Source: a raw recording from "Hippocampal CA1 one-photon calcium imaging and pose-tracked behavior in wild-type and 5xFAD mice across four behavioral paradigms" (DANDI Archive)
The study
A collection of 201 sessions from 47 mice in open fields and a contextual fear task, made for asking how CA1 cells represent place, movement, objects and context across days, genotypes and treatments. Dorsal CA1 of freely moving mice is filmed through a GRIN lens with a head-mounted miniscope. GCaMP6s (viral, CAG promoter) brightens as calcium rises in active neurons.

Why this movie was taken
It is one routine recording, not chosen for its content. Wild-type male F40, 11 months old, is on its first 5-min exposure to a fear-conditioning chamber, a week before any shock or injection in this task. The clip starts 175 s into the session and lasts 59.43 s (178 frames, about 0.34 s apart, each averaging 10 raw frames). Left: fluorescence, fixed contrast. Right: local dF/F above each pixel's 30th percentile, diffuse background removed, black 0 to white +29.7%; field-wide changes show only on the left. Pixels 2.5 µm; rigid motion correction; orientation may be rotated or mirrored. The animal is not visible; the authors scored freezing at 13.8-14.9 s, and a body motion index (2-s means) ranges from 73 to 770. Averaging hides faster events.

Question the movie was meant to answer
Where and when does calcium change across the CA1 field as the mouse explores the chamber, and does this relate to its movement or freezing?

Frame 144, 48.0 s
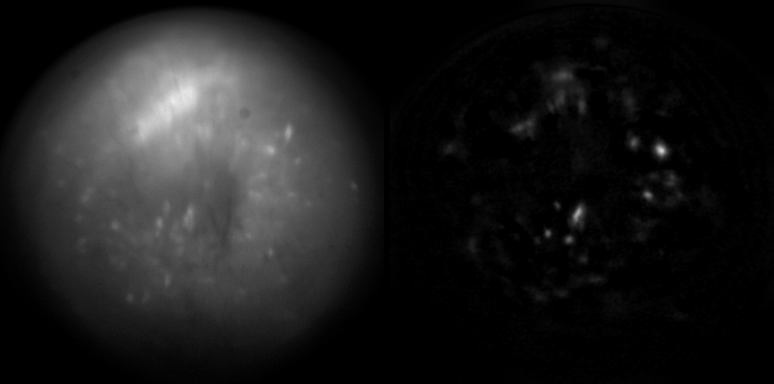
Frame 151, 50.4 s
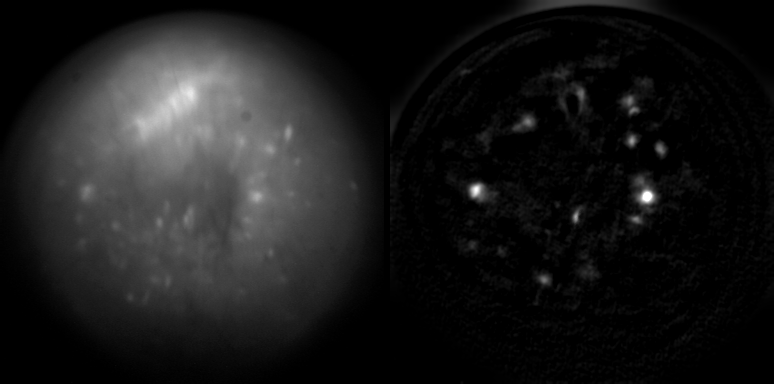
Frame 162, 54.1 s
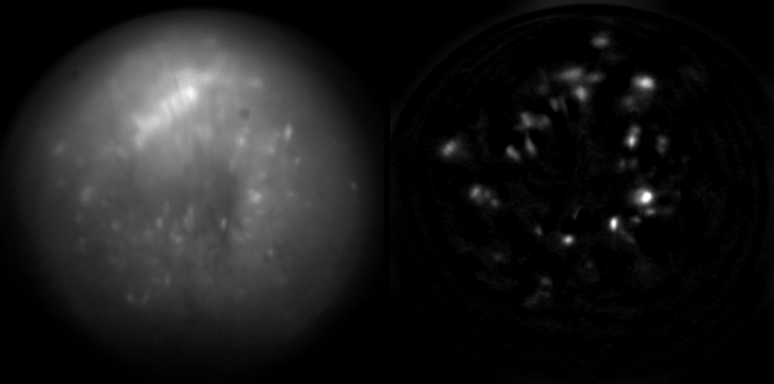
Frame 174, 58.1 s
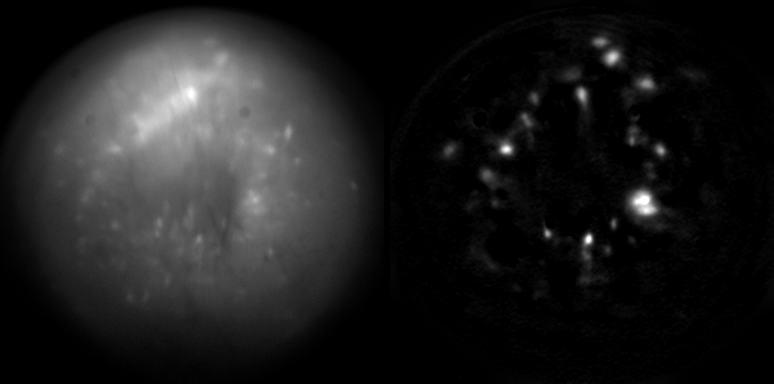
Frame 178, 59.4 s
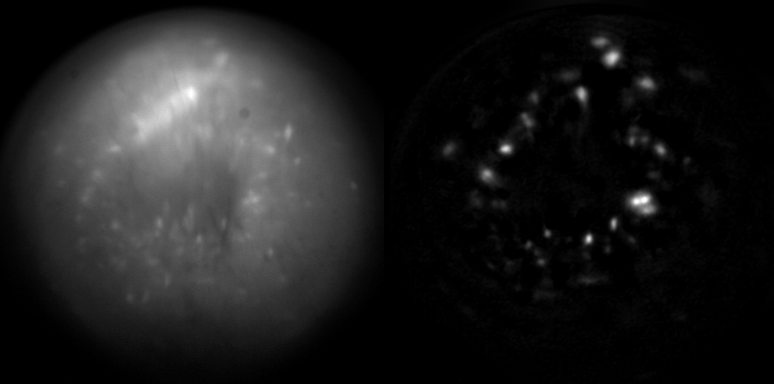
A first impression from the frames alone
Late active cells form a ring around a quiet centre. Seen: from about 50 s, and most clearly at 58.1-59.4 s, bright cells lie along an incomplete ring around a quiet centre, whereas the soft-edged soma and the elongated lower-cluster cells that dominated at 25-48 s are faint or absent. The notes record the new cells and the displacement but not this geometry. Established: GRIN lenses have field curvature, so an axial shift changes which annulus is in focus. Inference: part of the late turnover may be an optical change in which cells are sampled. A real change of ensemble remains possible because several cells rise and decay independently. This matters because such a shift could pass as remapping in a dataset built to measure ensemble change.

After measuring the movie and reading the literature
Late ring of active cells: mostly ordinary turnover
In the last ten seconds the glowing hippocampal cells outline a ring, but few active cells lie in the middle of this view at any time, and the ring is clearest when the few cells along its inner edge have gone quiet at different times and after a passing image shift has largely reversed.

Tests missing come first. I could not calibrate a known focus shift, see the animal's position, or use the rest of the session, so cause is inferred. The ring's statistics also went against it as a special event: a shuffle that re-picks the centre gives p = 0.024 for the last window, which was chosen by eye, but p = 0.26 for any window.

The ring itself is in the pixels. In frames 166-178 active cells lie along an incomplete, elongated loop around a dark middle. Activity within about 160 um of its centre falls from 0.26-0.48 of the total to zero. The raw panel agrees: in frames 170-178, 0 of 27 inner regions but 23 of 105 outer ones exceed +5%. Clipping or background subtraction therefore did not create it. The one-minute excerpt does limit how unusual it can be called.

Two facts make it ordinary. This view has few active cells in the middle in all six epochs, as do 2 of 5 other movies, one from the same mouse. And the inner cells did not stop together: 21 of 27 were last active before frame 145, 9 of them by frame 74, and 5 of 27 were still active in the last 30 frames. No other movie shows so lasting a ring, though F41 passes the criterion in 2 of 34 windows.

The optical idea does not explain the ring. An image change was real: around frames 149-168 specks moved about 2 px against tissue, diffuse light fell about 7%, and contrast fell. Coarse contrast did vary with radius, as the reader's idea requires, but it was kept inside the hole (1.04, 0.99) and lost outside (0.91-0.94). Fine contrast fell everywhere, least at 35-65 px, and includes motion blur. By frames 170-178 the specks were back in all but one frame and contrast was 0.92-1.01 of normal, yet the inner cells were then most silent. Four earlier single frames at similar displacement kept an inner share of 0.31-0.48, a weak control because calcium signals outlast one frame. Beyond 95 px coarse contrast stayed 5-6% low to the end, so a small focus effect on which outer cells appear is not excluded.

Inference: fixed sampling geometry gives the annulus, and turnover of a few cells empties its inner edge. GRIN sampling that depends on radius is known (PMC12048154), and CA1 place cells lack topography in print (PMC12933062). What is left as new is a single passing pattern. The record says nothing of it and no source paper was found.

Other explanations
1) Axial shift on a curved GRIN focal surface makes the ring: about 13%. For: around frames 149-168 specks moved about +1.9 px (up to 3.1) against tissue, diffuse light fell from 94 to 87, and contrast fell. In 149-158 coarse gain from centre outward is 1.04, 0.99, 0.91, 0.92, 0.94 and fine gain 0.78, 0.90, 0.82, 0.84, 0.74, so contrast does change with radius; another tiling gave coarse 0.91-0.94 at 50-80 px. Against: coarse loss lies outside the hole, the wrong sign; fine loss is not ordered by radius and includes motion blur. By 170-178 specks are within 0.8 px of baseline except frame 176 (1.5), and gain is 0.92-1.01, but the inner share is at its lowest. Four earlier frames at similar displacement (2, 53, 100, 102) have inner share 0.31-0.48. They are single frames, so this control is weak, because GCaMP6s signals outlast them. Coarse gain beyond 95 px remains 0.94-0.95 at the end.
2) Focus change adds some new outer cells: not excluded, about 25% as a minor contributor (overlaps the main account).
3) Coordinated, spatially organised switch: about 7%. Against: staggered stops (21 of 27 before frame 145), any-window p = 0.26, one episode in six movies.
4) Processing (30th-percentile baseline, clipping, median subtraction): about 5%. The raw signed panel shows the same change, so it is not the cause of the hole, though the display may deepen it.

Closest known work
Nearest opened: PMC12048154 (passages read): GRIN aberrations lower signal and resolution in lateral field, and a curved focal surface samples different neurons. Same: radius-dependent sampling through a GRIN lens. Differs: two-photon, 500 um diameter lenses, no change within a session. Left as new: only that a transient ring can appear in one routine one-photon clip. PMC12068630 (passages read): miniscope GRIN implants; cells at lens edge are distorted and may be excluded; no ring or focus shift. PMC12933062 (passages read): CA1 place cells show no topographic or clustered organisation; bears on rival 3; two-photon place tuning. PMC7685710 (opening only): GRIN aberration correction and synthetic calcium data. PMC12214772 (opening only): brain motion confounds fluorescence in free movement.

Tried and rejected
Circle fit to late cells (loose, off field centre). Correlation of inner share with speck displacement and diffuse light: significant over the whole clip (rho -0.25, 0.32), absent in frames 1-148 (0.07, p 0.42; -0.08, p 0.36), so carried by the late episode. Regional registration: no consistent radial expansion, medians at most 0.35 px overall and 0.25 px late. Whole-annulus gain stayed 0.88 at 65-95 px to the end; allowing local shifts per tile gives 0.99 coarse and 0.93 fine there, so the earlier value may partly be misalignment. Fine gain alone rejected as a focus measure: F34's outer fine gain falls to 0.58 without a ring. Corrected on review: fine loss is not ordered by radius. A check failed on a software argument and was rerun. NOT RUNNABLE: behaviour or position per cell, the rest of the 5-min session, and a known focus shift as calibration.

